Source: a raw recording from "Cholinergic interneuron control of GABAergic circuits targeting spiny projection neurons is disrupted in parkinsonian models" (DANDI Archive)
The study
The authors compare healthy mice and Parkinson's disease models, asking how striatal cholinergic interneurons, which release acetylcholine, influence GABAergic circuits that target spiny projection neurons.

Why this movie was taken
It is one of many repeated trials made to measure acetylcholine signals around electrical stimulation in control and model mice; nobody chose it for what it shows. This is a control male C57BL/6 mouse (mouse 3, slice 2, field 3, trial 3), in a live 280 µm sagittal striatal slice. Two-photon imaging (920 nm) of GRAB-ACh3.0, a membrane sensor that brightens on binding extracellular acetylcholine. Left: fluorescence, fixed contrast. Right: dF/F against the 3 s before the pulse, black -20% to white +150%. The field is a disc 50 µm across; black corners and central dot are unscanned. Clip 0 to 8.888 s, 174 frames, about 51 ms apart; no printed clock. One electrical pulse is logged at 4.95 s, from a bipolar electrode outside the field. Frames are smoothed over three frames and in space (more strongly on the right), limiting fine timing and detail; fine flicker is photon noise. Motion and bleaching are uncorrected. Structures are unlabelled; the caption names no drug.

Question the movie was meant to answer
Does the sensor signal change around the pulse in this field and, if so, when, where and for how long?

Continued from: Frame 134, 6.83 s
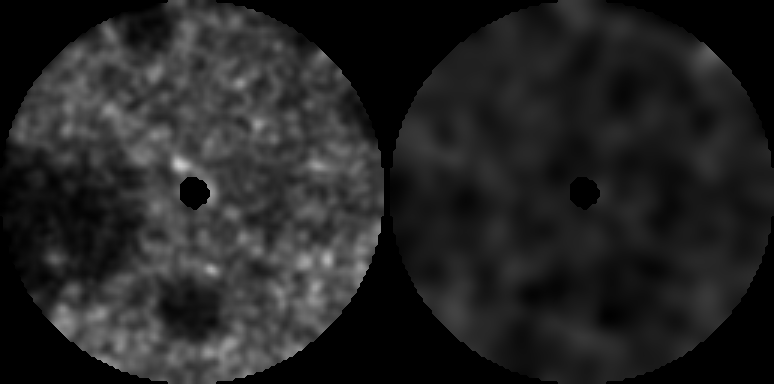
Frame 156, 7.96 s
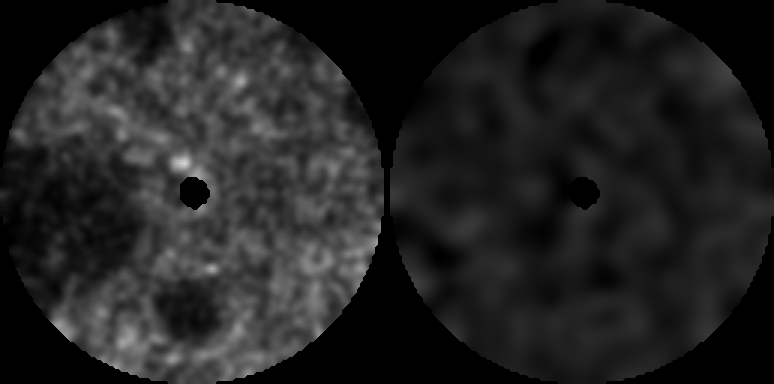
The neuropil stays at rest up to about 3 s after the pulse, with no further acetylcholine release that stands out from noise. dF/F patches stay mostly within 10–15% of zero and rearrange between sampled moments. The rim patch at 6.83 s is gone about 0.2 s later. Because sensor unloads quickly here, that fade alone cannot exclude a small release, but an isolated patch this small is more likely noise.

No broad arc like that at 4.62 s appears in this interval. Such spontaneous releases are therefore infrequent in this patch, or the cholinergic axons remain less active after the volley; one trial cannot separate these.

The average has drifted to about 2–3% below its pre-pulse reference. The drift is slow and began before the pulse, so gradual bleaching explains it better than a pause in cholinergic firing; a slight loss of acetylcholine tone cannot be excluded. The raw speck in the large sensor-poor zone is fainter at 7.96 s but still brighter than its surroundings.

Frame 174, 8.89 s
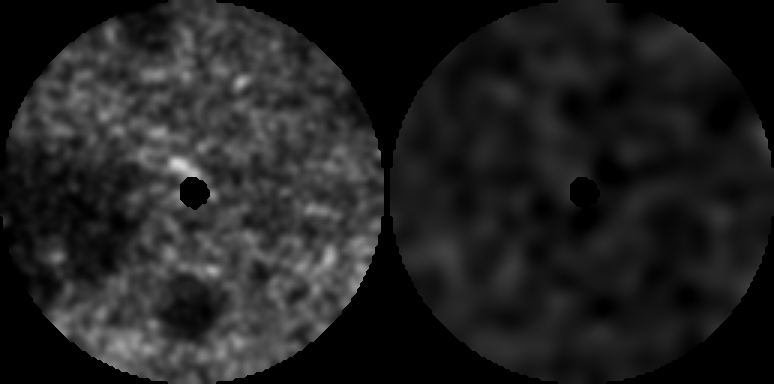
The neuropil stays at rest to the end of the clip, almost 4 s after the pulse, with no further acetylcholine release that stands out from noise. dF/F remains mostly within 10–15% of zero, on a slow drift to about 3% below reference. A spot at the inner edge of the large sensor-poor zone reaches perhaps 25–30% at 8.43 s and is gone by 8.58 s; small and isolated, it is probably noise. The raw speck inside that zone is distinct again; it brightened with the evoked response, so it is probably a sensor-bearing process, though of which cell is unknown.

Across the trial, the sensor reports two acetylcholine transients. The first, at 4.62 s, is local and spontaneous: an arc of neuropil reaches about half the evoked size and halves in about 0.1 s. The second is field-wide, peaking within about 0.1 s of the pulse, halving about 0.15 s later and back near baseline by about 0.75 s. One synchronous cholinergic volley, rapidly cleared by acetylcholinesterase, probably explains it. This trial cannot show the effects on GABAergic circuits.

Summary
Cholinergic interneurons supply most striatal acetylcholine through dense, overlapping axons, and acetylcholinesterase rapidly breaks it down. GRAB-ACh3.0 reports the acetylcholine bound to membrane sensor. From 0 to about 4.52 s, the neuropil showed no release distinguishable from photon noise; steady tone would be hidden in the baseline. At 4.62–4.67 s, an arc of about a quarter of the neuropil rose to about 34% on average, with spots near 50%, then halved in about 0.1 s: a local release without a logged stimulus. Around the logged pulse at 4.95 s, acetylcholine rose almost throughout the neuropil, averaging about 66% dF/F across the field at 4.98 s. The sensor-poor zones, probably cell bodies or axon bundles, responded much less, partly because dim areas are damped in dF/F. The signal had roughly halved by 5.14 s, fell to about 14% by 5.29 s and was near baseline by 5.70 s. One synchronous volley followed by enzymatic clearance probably explains this. No second release or broad undershoot stood out through 8.89 s; a slow drift to about −3% looks like bleaching.

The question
Yes: the movie clearly shows a sensor change around the pulse in this field. It covers nearly all the neuropil but is weak in the large sensor-poor zone. It is strong at 4.93 s, peaks around 4.98–5.03 s, has roughly halved by 5.14 s and is near baseline by 5.70 s, with a decay time constant near 0.17 s. The trace at 4.88 s precedes the logged pulse only through three-frame smoothing: the same centre-first trace appears then in most other slices, and the onset fits the logged time to within a frame. The centre-before-rim order reflects scan timing. A separate, local rise at 4.62 s is not part of the pulse response. One control trial cannot establish reliability, disease differences or effects on GABAergic circuits.

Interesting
1. Local release before the pulse (4.62–4.83 s). One axon arbor, or a few firing together, probably released acetylcholine spontaneously. The transient itself is nearly certain: it far exceeds noise, appears in raw fluorescence, leaves the opposite neuropil almost unchanged and decays much like the evoked signal. Its source is less certain, and it occurred once. The same neuropil then answered the pulse as strongly as the rest, so no depression was visible. Long unstimulated recordings, tetrodotoxin, a binding-dead sensor and simultaneous recording from a cholinergic interneuron would test this.

2. Rapid signal loss (4.98–5.39 s). The signal halves in about 0.15 s, and other slices here take about 0.15–0.25 s. Acetylcholinesterase probably sets much of this, since inhibiting it prolongs this sensor's signal in striatal slices (PMC13449880). How much is the sensor's own unloading is unknown. Unsmoothed line scans, brief acetylcholine puffs to measure off-rate, and a cholinesterase inhibitor would separate the two.

3. No visible undershoot or rebound (5.70–8.89 s). Interneurons may not pause, or tonic acetylcholine may contribute too little to the baseline to reveal a pause. Absence of a large, broad dip is fairly certain, since the field average follows its slow pre-pulse drift; the cause is not. Cell-attached recording would detect a pause, and a muscarinic antagonist that blocks this M3-based sensor would reveal any baseline tone.

